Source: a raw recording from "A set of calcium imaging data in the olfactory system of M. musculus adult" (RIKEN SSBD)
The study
In vivo two-photon GCaMP imaging of the adult mouse olfactory system (sensory neuron cell bodies, their axon terminals in glomeruli, mitral/tufted cells), comparing activity during nasal airflow and during odors at several dilutions.

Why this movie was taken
It is one of many odor trials, not chosen for its content, and may be uneventful. A living, tracheotomized mouse expresses GCaMP3 (brighter when calcium rises) in olfactory bulb mitral/tufted cells; that these are dendrites in glomeruli is inferred. Odor: valeraldehyde 1:100 (inferred from the file label) for 12 s; artificial sniffing, one cycle per 0.6 s (inferred). Stimulus times are not recorded; onset near 55 s is inferred from other trials of the series, so offset would be near 67 s. Both panels show the same 489 x 24 µm strip, 0.66 µm per pixel. Top: fluorescence in gray. Bottom: dF/F against the mean of 48-53 s; black no change, red +30%, yellow +80%, white +150% or more, blue -25%, cyan -50%. 255 frames, 0.110 s apart, each the mean of 3 scans, from 48.0 to 75.9 s of an 81 s recording. The dF/F panel is blurred (4 µm); detector offset, motion and bleaching are uncorrected.

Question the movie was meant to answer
Does the calcium signal change along the strip around the odor exposure, where, in which direction, and with what timing, including any relation to the sniff cycle?

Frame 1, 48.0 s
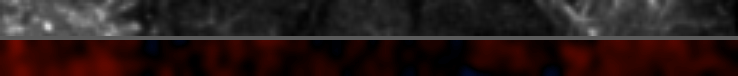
Mitral and tufted cells are the output neurons of the olfactory bulb. Each typically sends its apical dendrite into one glomerulus, where axons of sensory neurons sharing one odorant receptor release glutamate onto it. Depolarization and spiking let calcium into the dendrite, and GCaMP3 brightens over a few hundred milliseconds, while periglomerular and short-axon cells supply inhibition. The strip probably crosses several glomeruli: dense, strongly labelled tuft at one end, a branching, fibrous dendritic arbor toward the other, and between them dimmer rounded territories separated by dark gaps. Resting brightness reflects GCaMP amount and focus as well as calcium, so the dim territories need not be less active.

Tracheotomy separates nasal airflow from breathing, so imposed sniffs can drive the nose rhythmically. In other work, airflow alone can drive sensory neurons mechanically, and an odor adds receptor-specific excitation or, through local circuits, suppression. Valeraldehyde should therefore test which of these glomeruli respond, and in which direction.

No odor is expected yet. Calcium signal is near baseline, with a weak elevation, below about 30%, in both brighter end regions and patchily between. This could be a sniff-locked rise or spontaneous activity, but slight bleaching or motion would look similar; one frame cannot separate them.

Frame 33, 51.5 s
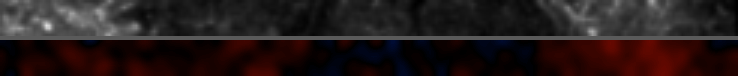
The output neurons are idling on a steady rhythm before the expected odor. Calcium signal in the dense tuft and the branching arbor rises and falls every 0.6 s, by about 6% either side of the mean, with no lasting rise. That period equals the imposed sniff cycle, so airflow through the nose is probably driving the sensory axons, and the dendrites follow. In other work, olfactory bulb rhythms tied to breathing are ascribed mainly to the pressure sensitivity of sensory neurons [PMC8007577]. A regular swing that returns to the same level rules out bleaching as its cause, though cyclic tissue movement along the optical axis could add to it.

The territories share the rhythm but not its timing or strength. The tuft runs slightly behind the arbor, so at 51.5 s the arbor is already about 8% up while the tuft is still climbing. The rounded middle territory swings less, about 4%, and roughly 0.1 s later, and the one past the dark gap only about 2%. Glomeruli with different input strength and latency would behave this way.

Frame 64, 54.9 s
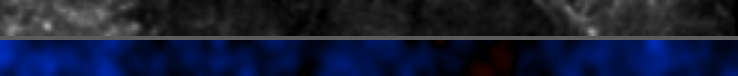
The output neurons keep following the sniff cycle, and nothing new starts before the expected odor. The low at 54.9 s, about 11% below the mean in the dense tuft and 8% in the branching arbor, is one of a series of troughs 0.6 s apart; the tuft was back at its mean at 54.6 s and the arbor about 4% above it. This suits a pause between airflow pulses rather than a loss of excitation specific to this moment.

Beneath the rhythm the tuft sinks slowly, by about 1% per second: its peaks slip from about 6% to zero and its troughs deepen from about 7% to 11% below the mean. The arbor drifts less, and the territory past the dark gap not at all. Adaptation to airflow or slight bleaching of the brightest tissue could cause this. A similar drift in other trials of this strip suggests it belongs to the recording routine rather than to this odor. Odor-evoked inhibition is unlikely, because the drift precedes the inferred onset.

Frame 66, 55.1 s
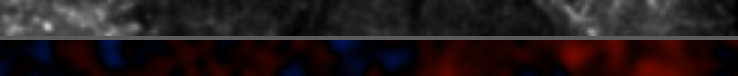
The output neurons rebound within about 0.2 s, probably as a new sniff delivers glutamate and calcium re-enters their dendrites. The branching arbor leads: it is back at its mean by 55.0 s and about 7% above it by 55.1 s, up to 13% in its brightest parts. The dense tuft is still low at 55.0 s and only regains baseline, and the rounded middle territory lags further. This is the same order as in earlier sniffs, so it probably reflects a fixed difference in input latency between glomeruli rather than anything new.

A third of a sniff cycle is a plausible rise time for GCaMP3, though a brief focus shift could also move most of the strip together. The rise coincides with the inferred odor onset, yet in the tuft and arbor it stays within the pre-odor range. The territory past the dark gap gains about 5%, slightly more than its earlier sniff peaks. This could be a first trace of odor, but it is near the noise; a rise that outlasts the next trough would support it.

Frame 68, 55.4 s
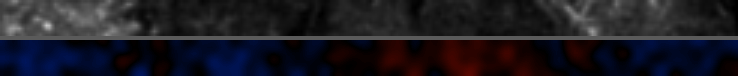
The output neurons with dendrites in the two end regions lose calcium signal again as the next trough of the 0.6 s sniff cycle arrives, so the rebound was brief rather than the start of a sustained odor response there. The dense tuft, which had barely regained baseline, turns down by 55.2 s and is about 4% below its mean at 55.4 s. The branching arbor is still about 5% up at 55.2 s, then slips to its mean.

The territory past the dark gap and the dim area beside it behave differently: both hold about 4-5% above baseline from 55.1 or 55.2 s through 55.4 s, when the end regions are falling. Their earlier sniff swings were only about 2%, so this could be a first, weak delivery of odor to a sensitive input, but it remains close to noise. The rounded middle territory also rises by 55.2 s, to about 4%, and is falling again at 55.4 s, which fits its usual late turn in each sniff. These different courses argue against uniform dimming.

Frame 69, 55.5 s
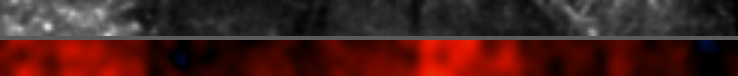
The output neurons are probably taking in the first strongly odor-laden sniff: calcium jumps within one 0.11 s step, and unevenly between glomeruli. The dense tuft swings from about 4% below its mean to nearly 20% above. The territory just past the dark gap, held slightly up at 55.4 s, climbs to about 27%, and the dim area beside it to about 18%. The rounded middle territory gains about 10%, while the branching arbor reaches only about 7%, an ordinary sniff rise.

The strong signal stops abruptly at the tuft's edge and at the dark gap, as expected if separate receptor-specific inputs drive neighbouring glomeruli. The territory that kept a faint elevation through the last trough is now the most strongly excited, which supports an early trace of odor there.

The timing, about half a second after the inferred onset, suits an odor response. A sniff-locked rise is also due now, but past the gap the jump is about ten times the usual swing. Persistence through the next trough remains the test.

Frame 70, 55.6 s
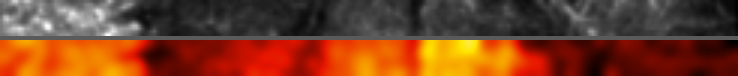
The output neurons in several glomeruli are now strongly excited, and this is very probably the odor response: in one 0.11 s step the calcium signal exceeds anything seen before the odor. The dim territory just past the dark gap leads at roughly 70-90%, and the dense tuft reaches about 50-60%. The rounded middle territory, only weakly up a moment ago, joins at a similar level, and the dim area nearer the tuft rises to about 25-30%. The branching arbor stays within about 10-15% of its mean.

That selectivity, with steep edges at the tuft and near the arbor, fits valeraldehyde exciting some receptor-defined inputs much more than others. It also makes a whole-field focus shift a poor explanation, so I give tissue movement less weight than before. The staggered recruitment could reflect input latency or strength. Percentages do not rank firing between glomeruli, because dim baselines and the uncorrected detector offset distort them. Whether the calcium outlasts this sniff is still open.

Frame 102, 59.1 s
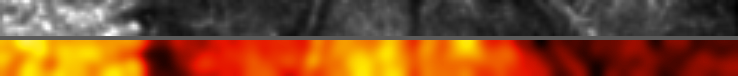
The output neurons reach their odor peak and then begin to adapt, while every sniff stays visible as a wave on top of the response. Between 56.1 and 56.9 s calcium signal crests at about 100% above baseline in the dense tuft and nearly 120% in the rounded middle territory and the one past the dark gap. From then on it rises and falls every 0.6 s, by about 30-35 percentage points in the tuft, never returning to baseline. Each sniff probably delivers a pulse of odor, and slow GCaMP3 decay bridges the pauses; the response thus persists through the troughs.

The glomeruli adapt unequally. Comparing crests, the early leader past the gap falls most, to about 80% by 58.6 s, while the tuft and the rounded territory keep 90-100%. The branching arbor does join, with a brief crest near 30%, then returns to crests of about 16% with troughs near its mean. Receptor adaptation, presynaptic inhibition of the axon terminals or periglomerular inhibition could each cause this. Bleaching alone fits poorly, since neighbouring regions decline at different rates.

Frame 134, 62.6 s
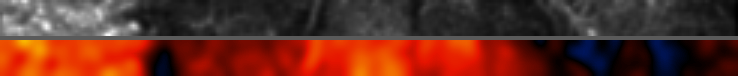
The output neurons still respond to every sniff at 62.6 s, but the odor response is waning while odor is presumably present. From the first to the last crest of this period, calcium signal eases from about 87% to 76% above baseline in the dense tuft, 93% to 75% in the rounded middle territory, 78% to 61% past the dark gap and 50% to 38% in the dim area beside the tuft. Between sniffs the tuft falls to about 42-45%, so 62.6 s, a trough, understates the excitation. Each 0.6 s wave probably marks an odor pulse riding on slowly adapting input; the unequal decline suits adaptation in separate glomeruli, though bleaching may contribute a little.

The branching arbor swings between about its mean and 15% above it in the same rhythm. Only its thin branches dip to 7-8% below, and only in the troughs, so odor-evoked suppression of these cells is not supported. Their average stays about 7% above the pre-odor level, which leaves a weak odor response or stronger sniff drive possible.

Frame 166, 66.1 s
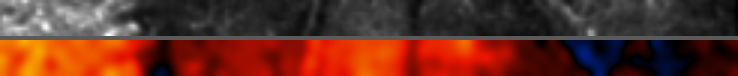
The output neurons now diverge in how well they hold their odor response. The dense tuft has reached a plateau, cresting near 75% above baseline with each sniff and falling to about 40% between them. The rounded middle territory keeps losing ground, its crests sliding from about 75% to 55%, and the territory past the dark gap slips only from about 61% to 53%. The dim area beside the tuft holds crests near 35-38%. Since the steady tuft is the brightest tissue, general bleaching is a poor explanation for the rounded territory's decline. Its sensory axons or the dendrites themselves are probably adapting further, or local inhibition is still building.

The branching arbor continues its 0.6 s rhythm, from about 15% above its mean at the crest to 4% below in the trough, averaging several percent above the pre-odor level. It is therefore not held down during the odor; only its thin branches dip further in the troughs, which slight defocus could exaggerate. The persistence of all these waves fits continued sniff-by-sniff delivery of odor.

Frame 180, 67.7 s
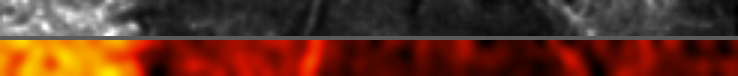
The output neurons of the middle territories are abruptly losing their excitation, very probably because valeraldehyde input is ending. From 67.1 to 67.7 s, one sniff apart, calcium signal falls from about 53% to 9-12% above baseline in the rounded territory and the one past the dark gap, and the sniff rise due at 67.6 s barely appears there. The dim area beside the tuft drops less, from 33% to 20%, and the thin process bordering the rounded territory stays at 35-40%.

The dense tuft weakens only slightly: its trough at 67.4 s reaches about 34%, a little lower than before, and by 67.7 s it is back at about 60% instead of the usual 72%. That divergence argues against bleaching or a field-wide focus shift, and the timing matches the inferred 67 s offset. Residual odor acting on a more sensitive receptor, or airflow drive, could sustain the tuft; local inhibition might hasten the fall elsewhere.

The branching arbor keeps its 0.6 s rhythm through the offset, near its mean at 66.1, 66.7 and 67.4 s and 8-14% above it between. Sniffing therefore continued while the odor stopped.

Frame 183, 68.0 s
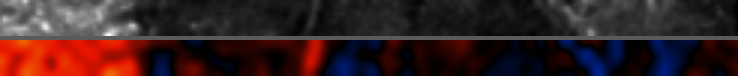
The output neurons lose calcium together in what is probably a between-sniff trough just after the odor. The dense tuft falls slowly at first, then faster, from about 60% to 31% above baseline by 68.0 s. The branching arbor slips from about 13% above its mean to about 3% below, as its 0.6 s rhythm predicts after the 67.4 s low. The tuft is near its 67.4 s level, so this drop alone does not show its odor drive ending; a weaker next rebound would.

The middle territories have now lost essentially all their odor excitation and lie within a few percent of baseline, and the dim area beside the tuft fades to about 3%. Their small dips are within noise and the trough, so they do not establish post-odor inhibition. The thin process still holds about 25-30%, so it probably belongs to a cell driven by a different glomerulus from the one it borders. The tuft made falls of similar size between sniffs throughout the odor, so this one needs no special cause, although tissue movement along the optical axis may add to it.

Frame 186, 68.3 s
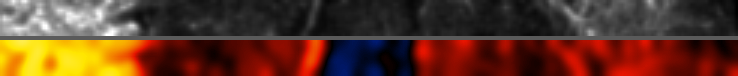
The output neurons are excited again, probably by the next sniff. The branching arbor leads, rising from just below its mean to about 9% above it by 68.1 s and 21% at 68.2 s. That is higher than its sniff crests of about 14% late in the odor, so the end of the odor may have released these cells from inhibition, or airflow may drive them better once the odor is gone. The dense tuft barely moves until 68.1 s, then climbs to about 74% by 68.3 s. This exceeds its previous rebound and equals its crests during the odor, so its drive has not waned; residual odor on a sensitive input is likely, since pre-odor airflow produced much smaller rises. The dim area beside the tuft and the territory past the dark gap also rise, by about 10-15 points.

The rounded middle territory does not follow: it slides from about its baseline to 4-5% below, with sharp edges at the thin process and the dark gap. A uniform focus shift fits poorly. Post-odor inhibition or adapted sensory input could hold it down, but one cycle at so small a deficit cannot separate these.

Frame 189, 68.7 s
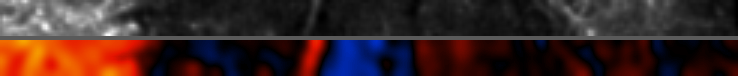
The output neurons of the rounded middle territory sink further below their pre-odor mean, to about 10%, while the others are relaxing after the sniff. The territory missed that sniff's rise and now joins the fall, so its low lasts through both phases of the cycle. Its steep borders and the still slightly raised territory past the gap argue against uniform bleaching or defocus, strengthening the case for post-odor suppression. Periglomerular inhibition could cause it, but so could adapted sensory axons: the baseline probably includes airflow drive, so losing that input would lower calcium without active inhibition. Dim signal and detector offset make the depth uncertain.

The dense tuft declines from about 74% to 42%, and the thin process eases to about 25%. The branching arbor falls to near its mean and the dim area beside the tuft to around baseline, about when the next trough is due. The tuft therefore remains strongly elevated more than a second after the inferred offset, which suits lingering odor drive plus slow GCaMP3 decay.

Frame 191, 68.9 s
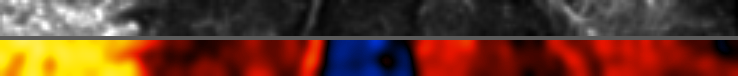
The output neurons take in another sniff: calcium begins rising by 68.8 s and is high at 68.9 s, about 0.6 s after the last peak, strengthening the case for sniff-locked drive. The branching arbor leads again, reaching about 19% above its mean by 68.8 s and then holding. The dim area beside the tuft also gains most of its 15 points in that first step. The dense tuft climbs more in the second, to about 79%, slightly above its previous peak, so its drive is still not waning nearly two seconds after the inferred offset.

The territory past the dark gap rises late, from about 10% to 26%, while the rounded middle one stays about 10% below its mean and shows almost no rise at a second sniff. Both were excited by the odor, so their divergence suggests glomerulus-specific recovery and makes field-wide movement a poor explanation. Adapted sensory axons, presynaptic inhibition or local inhibition of the dendrites could each keep the sniff drive from registering there; calcium alone cannot distinguish these.

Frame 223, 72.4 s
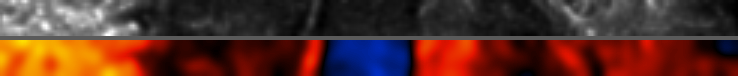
The output neurons settle into a divergent after-state in which excitation first grows and only then eases. With each 0.6 s sniff the dense tuft crests higher, from about 83% above baseline at 69.0 s to 90% at 70.7 s, above its late-odor crests near 75%, and it still reaches 77-87% at later crests. Its lower values at 71.2 and 72.4 s fall on the way up to a crest and are not lost excitation. This looks like a rebound after the odor, as expected if falling odor concentration relieves inhibition or adaptation, with residual odor still driving a sensitive receptor.

The territory past the dark gap recovers alongside: its crests climb from about 35% to 55% by 70.7 s and hold near 50-55%, about its late-odor level. The branching arbor crests near 20%, more than twice its pre-odor sniff peaks, so its airflow drive also appears enhanced.

The rounded middle territory remains 10-15% below its mean. It carries a faint sniff ripple, about half its pre-odor size, so input to it is not wholly absent. With both neighbours above baseline, uniform bleaching or defocus fits poorly; weakened sensory drive and active inhibition remain indistinguishable.

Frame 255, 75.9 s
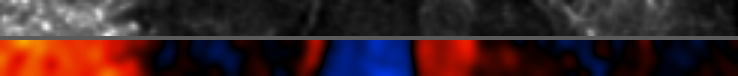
The output neurons keep their divergent after-state to the end, while the lingering excitation drains away slowly. The ups and downs follow the 0.6 s sniff. Comparing crests, the dense tuft eases from about 81% above baseline at 72.6 s to 70% at 75.6 s, the territory past the dark gap from about 51% to 43%, and the thin process also declines. The last moment, 75.9 s, falls near a trough, so its 37% in the tuft and 21% past the gap understate what remains. Odor clearance or adaptation probably contributes to the decline.

The branching arbor still swings between about its mean and 17-19% above it, so sniff drive persists almost unchanged. That steadiness argues against strong bleaching or defocus over these seconds.

The rounded middle territory stays about 10-15% below baseline, nearly nine seconds after the inferred offset, with only a small sniff ripple. That outlasts GCaMP3 decay and suits prolonged sensory adaptation or inhibition. In other work, glomerular responses weakened after a 30 s odor recovered when the olfactory nerve was stimulated directly, placing that habituation in the sensory neurons [PMC4585128]. Recovery is not seen here.

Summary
Mitral and tufted cells carry the bulb's output. Their dendrites probably receive odor input in separate glomeruli here, and GCaMP3 reports the resulting calcium. Before the odor, calcium swung every 0.6 s by about 6% either side of the mean in the dense tuft and branching arbor, plausibly with each sniff. At 55.5-55.6 s the tuft and middle territories became strongly excited. They crested at roughly 100-120% above baseline around 56.1-56.9 s, then declined, probably through adaptation, while a sniff wave continued. By 63-66 s the tuft had a plateau, with crests near 75% and troughs near 40%, whereas the rounded middle territory kept falling. The arbor responded only briefly, to about 30%, then swung between its mean and 15% above.

Around 67.1-67.7 s, near the inferred offset, the middle territories lost their excitation. The tuft weakened for about one sniff, then rebounded to crests near 90% at 70.7 s and still reached 70% at 75.6 s. The territory past the dark gap regained crests of 55% by 70.7 s, whereas the rounded territory sank 10-15% below baseline and stayed there.

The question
Partly answered. Calcium clearly changes around the odor: it rises in the tuft and middle territories from 55.5-55.6 s, lasts throughout the exposure, and diverges after 67 s. The steep, differing borders make uniform movement or bleaching a poor explanation. The signal also follows a 0.6 s cycle from start to end, matching the inferred sniff period. The wave grows with odor excitation, and regions crest up to 0.1 s apart, which favors sniff-locked drive. This remains unproven, because airflow was not recorded; sideways tissue movement at this rhythm is under 0.1 µm, but movement along the optical axis could contribute. Odor-evoked suppression of the arbor is not supported: averaged over the sniff, it stays slightly above its pre-odor level. Three further trials of the same strip and odor repeat the onset, the unequal decline, the rebounds and the low in the rounded territory. Stimulus times are inferred, so latencies are approximate, and repeats from one strip do not show how other animals respond.

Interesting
1. The rounded middle territory switches from excitation to a low lasting at least seven seconds, with a sniff ripple about half its earlier size. Its sensory axons may be adapted, or inhibition may persist. I am confident of the low, which recurs across trials, but not of its cause or depth. Imaging axon calcium or glutamate release alongside the dendrites, with and without GABA receptor blockers, would help separate these.

2. The tuft and the territory past the gap both dip at odor offset and then rebound, the tuft above its late-odor level. Release from inhibition or adaptation as the odor thins, with lingering odor on sensitive receptors, could explain this. The rebound is clear and repeats; the mechanism is a guess. Varying concentration and duration while measuring nasal odor would test it.

3. The arbor leads the tuft in the sniff rhythm, by about 0.03 s before the odor, 0.05 s during it and 0.1 s afterward, and similar leads recur in the other trials. Airflow and odor may drive glomeruli with different latencies; in other work, diverse inhalation timing was proposed to arise first in sensory input and then through local inhibition [PMC6597857]. I am fairly confident of the order, but not of its cause, because movement could bias it. Faster imaging with a calcium-insensitive reference and recorded airflow would test it.

